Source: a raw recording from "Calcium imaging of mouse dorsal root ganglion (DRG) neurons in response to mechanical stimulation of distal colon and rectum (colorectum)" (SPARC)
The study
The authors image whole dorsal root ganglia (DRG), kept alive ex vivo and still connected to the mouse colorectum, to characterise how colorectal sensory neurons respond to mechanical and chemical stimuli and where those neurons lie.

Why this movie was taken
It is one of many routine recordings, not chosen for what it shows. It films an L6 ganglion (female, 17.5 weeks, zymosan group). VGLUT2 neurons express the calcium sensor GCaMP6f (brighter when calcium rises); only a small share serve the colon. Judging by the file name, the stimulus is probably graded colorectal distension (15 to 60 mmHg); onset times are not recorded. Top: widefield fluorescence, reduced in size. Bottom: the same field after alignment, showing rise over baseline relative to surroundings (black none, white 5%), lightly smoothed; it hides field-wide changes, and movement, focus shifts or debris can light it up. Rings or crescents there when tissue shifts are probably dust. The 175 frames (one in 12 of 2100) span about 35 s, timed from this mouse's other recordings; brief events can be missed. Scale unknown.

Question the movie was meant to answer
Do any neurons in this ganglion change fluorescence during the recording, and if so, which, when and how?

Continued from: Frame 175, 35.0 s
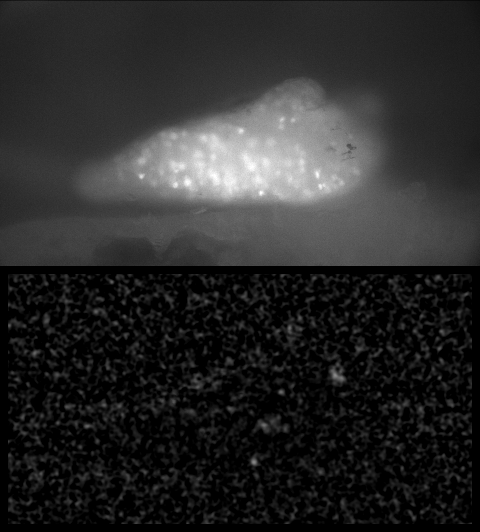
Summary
The L6 ganglion holds sensory somata whose peripheral endings can turn gut stretch into spikes. Spikes reaching a soma admit calcium, which GCaMP6f reports. Most VGLUT2 neurons kept a steady glow, without secure transients.

The ganglion was displaced four times, from about 6.0 to 10.5, 12.3 to 16.9, 18.7 to 23.5 and 25.1 to 30.2 s, with rests of about 1.5 s. The first two shifts were small, the third larger, and the fourth exceeded a soma's width and defocused the tissue. In the laboratory's protocol, distension runs through 15, 30, 45 and 60 mmHg in 5 s steps (PMC6513768), so the shifts probably mark those steps. Dark-centred somata and lit margins came with them and were not firing.

One soma-sized rise near the lower edge (0.5 to 3 s, weak tail to about 4.4 s) looks like a real transient. A broader signal at the shoulder grew from about 14.5 to 18 s and lasted to the end. Mid-ganglion patches and the band beside the upper lobe flickered together throughout, as swaying material would.

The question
Partly answered. The lower-edge cell is the best candidate for a calcium transient: fast onset, about 2 s near peak, and half gone about 0.4 s after the plateau ended. It came before the first shift, so it was probably spontaneous. The shoulder changed persistently by about 5%, but too slowly for a fast GCaMP6f response, over an area two to three soma widths across, and without falling when the ganglion came to rest at 17.1 s. Its extra brightness in the third and fourth displacements was shared by blurred tissue beside it, so that part is probably defocus. No soma brightened and faded with the first two shifts, when focus was good. In the last two, defocus could hide responses, including those of high-threshold afferents. No neuron can be assigned to the colon.

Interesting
The ganglion's own movement may reveal the missing stimulus times. Two other distension recordings from this mouse show shifts at nearly the same four times, while two mucosal-shear recordings lack this series. Confidence is high that the shifts follow the stimulus protocol and moderate that they grow with pressure. A pull through the attached nerve is the likely route. A synchronised pressure trace would confirm it.

The shoulder's slow rise could be an unusual afferent that keeps firing, perhaps sensitised by zymosan, or a fold or shading material that shifted and stayed. A non-neuronal cause is somewhat likelier, with low to moderate confidence. It is flat in the other recordings checked from this mouse. Optical sectioning, a calcium-insensitive fluorophore and nerve block would decide.

The mid-ganglion flicker swaps between two places in step with a band just outside the lobe. It does so in all five recordings examined from this mouse, keeping its place on the tissue when the field is offset. That excludes dust fixed on the camera and makes neurons unlikely; a strand or membrane attached to the ganglion and swaying in the bath is a guess. Stopping the bath flow would test it.

